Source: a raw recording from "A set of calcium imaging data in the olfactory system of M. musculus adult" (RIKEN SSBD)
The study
In vivo two-photon GCaMP imaging at several levels of the adult mouse olfactory system, comparing activity during nasal airflow (natural breathing, artificial sniffing or continuous flow) and during odors at several dilutions.

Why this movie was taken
It is one trial of a series pairing guaiacol 1:1000 or acetophenone 1:100 with periodic or continuous airflow. This one is guaiacol with periodic airflow, one artificial sniff per 0.6 s (odor, dilution and airflow inferred from file labels; sniff period also from the series' signals). It shows mitral/tufted cells of the olfactory bulb, inferred to be dendrites in glomeruli; GCaMP variant not recorded. Both panels show the same 509 x 24 µm strip, 0.66 µm per displayed pixel. Top: fluorescence, fixed contrast. Bottom: dF/F against the mean of 47-52 s, blurred by 4 µm: black no change, red +30%, yellow +80%, white +150% or more, blue -25%, cyan -50%. 207 frames, 0.106 s apart, each the mean of 3 scans, cover 47.0-68.8 s of a 76 s recording. Stimulus times are not recorded; odor onset at about 54 s is inferred, offset unknown. No motion or bleaching correction, so drift or focus shifts can look like signal. Not chosen for what it shows; it may be uneventful.

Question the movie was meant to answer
Does fluorescence along the strip change with the sniff cycle or around the inferred odor time, and if so where, when and in which direction?

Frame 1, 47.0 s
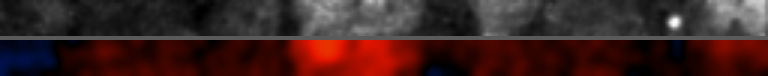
The dendritic tufts of mitral and tufted cells, the output neurons of the olfactory bulb, probably fill the brighter patches along this strip. Each patch would be a glomerulus, where the tufts receive glutamate from the axons of sensory neurons that share one odorant receptor, while periglomerular and short-axon cells shape that input by inhibition. GCaMP reports the calcium that enters when the tufts depolarise and fire. From other work, many sensory neurons also respond to the pressure of airflow, so a sniff alone can drive some glomeruli [PMC3027679]. The trial tests how that rhythm, one sniff per 0.6 s, combines with guaiacol, inferred to arrive near 54 s.

Now, before the odor, one central glomerulus, about 80 µm wide, is already active: its calcium signal stands roughly 25% above its own 47-52 s mean, up to about 35% in its brightest part, and is raised across its whole width. Its neighbours are only slightly raised, and one end of the strip is slightly below its mean. Such a local rise fits the active phase of a sniff in an airflow-sensitive glomerulus, but one frame cannot separate this from spontaneous activity or a slow decline. The compact, soma-sized bright spot, perhaps a juxtaglomerular cell, is near its mean, so its brightness reflects resting fluorescence rather than a response.

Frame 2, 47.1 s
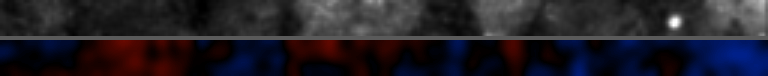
The central glomerulus loses nearly all of its raised calcium within about 0.1 s: its tufts fall from about 25% above their mean to within a few percent of it, across their whole width. This argues against a slow decline as the main explanation for the earlier signal and suits a brief burst of input that has ended, probably the close of one sniff, with calcium being pumped out and buffered. Feedback inhibition from periglomerular cells may help cut the burst short, but that is a guess.

The drop is fast for GCaMP, whose decay usually takes a few tenths of a second, and tissue at the far end past the bright soma also falls, from about 10% above its mean to 10% below. A small focus shift could therefore contribute, although the soma keeps its place and its signal stays near its mean. Not everything falls: the dimmer tissue farther along, on the opposite side of the central glomerulus, stays slightly raised, within possible noise. Only a repeat every 0.6 s would tie this to sniffing.

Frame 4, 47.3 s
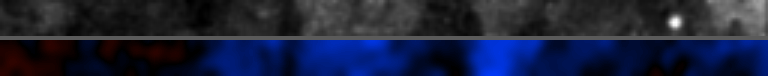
The tufts on the soma side of the strip, including the central glomerulus, sink below their mean together, probably reaching the quiet phase between sniffs. The central glomerulus is about 17% below within 0.1 s and has barely begun to recover, at 13% below, by 47.3 s, while the next glomerulus toward the soma keeps falling, to about 20% below. Because the reference mean includes active phases, these values can simply mean that sensory input has paused and calcium is being cleared; they do not demonstrate inhibition.

The tissue past the soma bottoms out first, near 30% below, and has largely recovered by 47.3 s, to about 7% below. Glomeruli can follow a sniff at different phases in other work [PMC7378796], but one rebound could be noise. The opposite end of the strip does not join the trough: it stays 2-3% above its mean. That difference, the steadier gap beside the central glomerulus and the nearly unchanged soma argue against uniform dimming, though local focus shifts remain possible.

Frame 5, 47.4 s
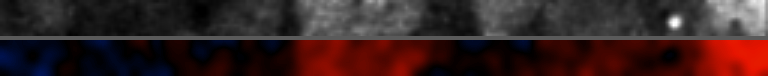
Calcium surges back into the tufts on the soma side, probably as the next sniff reaches their sensory axons. Within about 0.1 s the central glomerulus climbs from roughly 13% below its mean to 14% above, across its whole width. The tissue past the soma reaches about 28% above, so its rebound in the last frame now looks like an early start rather than noise. The next glomerulus toward the soma only returns to near its mean, so it is either less strongly driven or later.

High, low and rising again in about 0.4 s fits a 0.6 s rhythm if the peak is still to come, but one cycle is not proof. The opposite end moves slightly the other way, to about 3% below its mean; a delayed sniff phase, lateral inhibition, tissue movement or noise could explain so small a change. The soma barely changes, which argues against uniform brightening but not local focus shifts.

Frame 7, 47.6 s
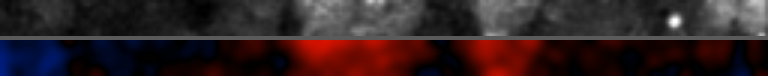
The glomeruli follow the sniff in sequence, as if one sniff drives each at its own phase. Calcium in the tissue past the soma has already fallen, from about 28% above its mean at 47.4 s to near its mean now. The central glomerulus peaks in between, roughly 26% above, and has dropped to about 16%. The next glomerulus toward the soma climbs from near its mean to 16-18% above and holds there while the central one falls, so it is later rather than undriven. Such staggering could come from sensory neurons with different airflow sensitivity or position in the nose, or from local inhibition delaying the tufts; these are guesses.

The central glomerulus is high again 0.5-0.6 s after its first high, as one sniff per 0.6 s predicts, though one repeat is not proof. The opposite end sinks a little further, to about 7% below. The staggered peaks and steady soma argue against one uniform focus shift, but not against tissue tilting with each sniff.

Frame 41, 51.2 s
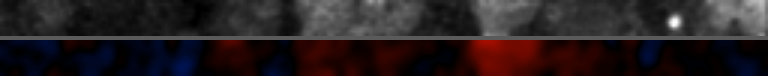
The tufts keep the same staggered rhythm nearly four seconds on, with a 0.60 s period, so each glomerulus responds at its own fixed phase of every sniff. The tissue past the soma leads, swinging from about 30% below its mean to 27% above within 0.2 s. The central glomerulus lags it by about 0.05 s and the next one toward the soma by about 0.10 s; that late glomerulus is now about 14% above while the others have faded to within 5% of their mean.

The late glomerulus sits between earlier-rising neighbours, and a patch on the other side of the central glomerulus also rises early. This looks less like a wave or simple tilt along the strip than like separate inputs, perhaps differing in airflow sensitivity or local inhibition. When the same glomeruli receive continuous airflow in another trial, the 0.6 s swing is absent, so the pulsed airflow drives it. Tissue movement caused by the pulses themselves is not excluded, but the steady soma makes it a minor part at most. The opposite end again moves weakly against the others, by only about 4%. The lower central signal now reflects a later phase, not a lasting decline.

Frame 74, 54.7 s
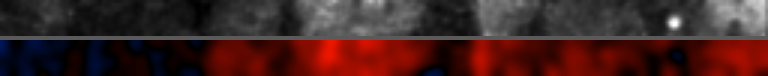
The tufts are still following the sniffs, and no separate guaiacol response is visible by 54.7 s. The central glomerulus peaks about 23% above its mean near 54.1 s, sinks about 20% below at 54.4 s, and is 21% above again by 54.7 s, close to one 0.6 s sniff. These peaks do not exceed those before the inferred odor onset near 54 s. The odor may not have reached the sensory neurons yet, or may bind these glomeruli's receptors weakly.

The order also survives: tissue past the soma has recovered to its mean at 54.5 s, while the late glomerulus remains about 18% below. The leading tissue takes about 0.3 s to fall and 0.2 s to rise, as expected if calcium enters quickly and clears more slowly. The central trough matches those of earlier sniffs. The opposite end brightens once by about 15% near 51.4 s, for roughly 0.2 s and with no shift of the soma; it does not recur here and its cause is unclear.

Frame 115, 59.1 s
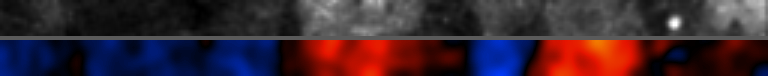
Guaiacol has probably reached the sensory neurons at about 55.0 s, and within one sniff it reshapes every glomerulus in view. The broad glomerulus just before the soma jumps from 7% below its mean at 54.9 s to about 110% above at 55.15 s, then fires with each sniff, peaking 85-95% above and falling only to about 5-25% above in between. Its sensory neurons probably bind the odor, with each sniff adding calcium before the last load clears. The tissue past the soma responds too, peaking 74% above on the first odor sniff and about 40% above by 58.9 s, as if it adapts.

The narrow glomerulus between the broad and central ones is first excited, to about 50% above its mean at 55.25 s, and only then driven down. By about 57 s it stays below its mean at every phase, with troughs near 28% below. A brief excitation followed by suppression over several sniffs fits inhibition recruited through periglomerular or short-axon cells, though falling sensory drive could do the same.

The central glomerulus misses its sniff peak as the odor arrives. It then cycles between about its mean and 25% above, nearly 0.2 s later in the sniff than before, so that it peaks as the broad one falls. The patch on its other side loses its positive peak, and the dim tissue beyond settles about 6% below. Opposite changes across a sharp glomerular border, with a steady soma, argue against a simple focus shift. A repeat of the trial shows the same pattern.

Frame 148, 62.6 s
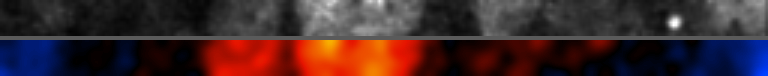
The guaiacol drive ends abruptly near 61 s, and activity passes at once to glomeruli that were weak during it. The broad glomerulus still peaks about 90% above its mean at 60.6 s, then fails to respond to the next sniff and returns to its small airflow swing of about 10% either way. A stop this sharp after ten even responses suggests that the odor has left the airflow, rather than gradual adaptation.

On that same missed sniff the patch beside the central glomerulus leaps from about 10% below its mean to nearly 40% above, within 0.3 s. The central glomerulus climbs from about 20% to 57% above by 61.4 s, higher than on any odor sniff, then ripples between 30% and 50% above without returning to baseline. The narrow glomerulus recovers more slowly: it is about 30% below at 61.1 s and first rises above its mean, by 7%, at 62.55 s. The tissue past the soma drops below its mean.

The jump could be release from lateral inhibition, an off response or a slow excitation unmasked when inhibition stops. In other work, off responses occur in a few percent of glomeruli and juxtaglomerular cells [PMC3578271]. The same switch appears in a repeat trial and under continuous airflow, which makes a chance focus shift unlikely. Sniff locking persists: the patch peaks at 61.8 and 62.45 s, and the central glomerulus 0.1-0.2 s later.

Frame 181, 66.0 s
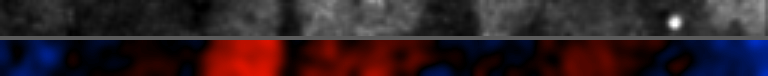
The bulb is settling back toward its pre-odor, sniff-driven state, though not completely. The central glomerulus still does not reach its baseline mean, but its range has fallen from about 26-42% above to 7-23% above. A decline spread over seconds is too slow for GCaMP decay alone. It probably means that a lingering drive is fading, such as residual guaiacol in the nasal mucus, an off response or release from lateral inhibition. The neighbouring patch settles less: it still peaks about 25% above its mean on every sniff, roughly twice its pre-odor swing.

The narrow glomerulus has regained its late sniff response, swinging from about 20% below its mean to 15% above. Near 65.9 s it is still low while the patch beside the central one has already risen, and the broad glomerulus follows closely, so its late place in the sniff is back. Its suppression during the odor was therefore reversible.

The tissue past the soma still follows each sniff but stays about 8-35% below its mean, without its former positive peak. Adaptation or lasting inhibition after guaiacol could explain this. Bleaching is a weaker explanation, because in an acetophenone trial of the same series this tissue regains its full swing by the same time.

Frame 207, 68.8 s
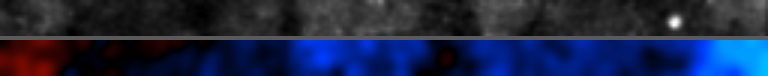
The lingering drive to the central glomerulus has largely run out, and sniffs again carry its tufts below their mean. Its calcium sinks to about 14% below at 68.3 s, where near 66 s it was still above the mean, and peaks only about 5% above near 68.4 s. Before the odor it swung between about 20% below and 12-29% above, so its rhythm is back but roughly halved, perhaps from adaptation or lasting inhibition.

The current frame falls in the quiet phase, so much of its drop from 66.0 s is sniff timing. The sequence persists: the patch beside the central glomerulus and the broad glomerulus peak at 68.4-68.5 s, the narrow one near 68.6 s. The broad and narrow glomeruli are close to their pre-odor swing, but the patch still peaks 22-32% above its mean, about twice its earlier height. Tissue past the soma swings from nearly 40% below to just under its mean.

The opposite end rises about 10% as the others fall, so a little tissue movement may add to the rhythm. The reversible, glomerulus-specific changes still point mainly to neural activity, with guaiacol probably leaving an imprint on the sniff response that outlasts its direct drive by several seconds.

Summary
Mitral and tufted cell tufts, inferred to fill these glomeruli, receive sensory input with each sniff, and GCaMP reports the resulting calcium. From 47 to 54.9 s, the glomeruli rose and fell every 0.60 s in a fixed order: tissue past the soma first, then the broad glomerulus and the patch, then the central glomerulus about 0.05 s after the leader and the narrow one about 0.10 s after it. At about 55.0 s the broad glomerulus before the soma jumped within one sniff to 110% above its mean and kept peaking at 85-95% until 60.6 s, probably because guaiacol excites its sensory neurons. The tissue past the soma responded but declined from 74% to 36%. The narrow glomerulus was excited for one sniff, then suppressed. The central one missed a sniff, then cycled from about its mean to 25% above, nearly 0.2 s later in the sniff. Near 61.0 s the broad response stopped between one sniff and the next, and the central glomerulus and neighbouring patch rose together, to 57% and nearly 40%. The central high faded over about 5-6 s. By 68.8 s sniff-paced dips below the mean had returned with about half the earlier swing, the patch still swung more than before and the tissue past the soma stayed low, so recovery was incomplete.

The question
Yes, on both counts. Fluorescence follows the sniff cycle: before the odor the central glomerulus swings between about -25% and +29%, the tissue past the soma between about -29% and +30%. This rhythm is absent in trials with continuous airflow, so the pulsed airflow drives it. Around the inferred odor time, nothing changes until 54.9 s; from 55.0 to 60.9 s the broad glomerulus and the tissue past the soma increase, the narrow one rises and then falls, the patch loses its peak, and the central glomerulus changes phase. From 61.0 s the direction reverses: the broad one stops while the central glomerulus and the patch increase. A second guaiacol trial repeats all of this, and acetophenone gives a different pattern, which supports an odor effect. The odor times are still inferred, about 55 to 61 s from the response itself. Focus movement could add a little to the rhythm but poorly explains opposite, repeatable changes across sharp borders.

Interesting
1. The central glomerulus's largest response, with that of the patch, starts on the very sniff at which the broad glomerulus stops responding. The same switch occurs in the repeat trial and under continuous airflow. Release from inhibition or an off response therefore fits better than a late direct odor drive, but the cause is not shown. Varying odor duration while recording odor concentration would show whether it follows offset.

2. The narrow glomerulus is excited to about 50% above its mean on the first odor sniff, then falls to nearly 30% below beside an excited neighbour, and recovers. Delayed lateral inhibition is plausible, with moderate confidence; falling sensory input could do the same. In other work, odor suppression of tufts persists when presynaptic inhibition of the sensory axons is blocked [PMC8578712]. Imaging sensory axon terminals together with the tufts, or silencing short-axon or periglomerular cells, would separate these.

3. Neighbouring glomeruli peak at different sniff phases, repeatable across trials, and the odor moves the central glomerulus nearly a third of a cycle later. Phase could reflect airflow sensitivity, odor affinity or inhibition. I am confident of the order and the shift, much less of the opposite end, which moves by only about 4% against the others. Faster imaging with a calcium-insensitive marker and varied sniff rates would test this.

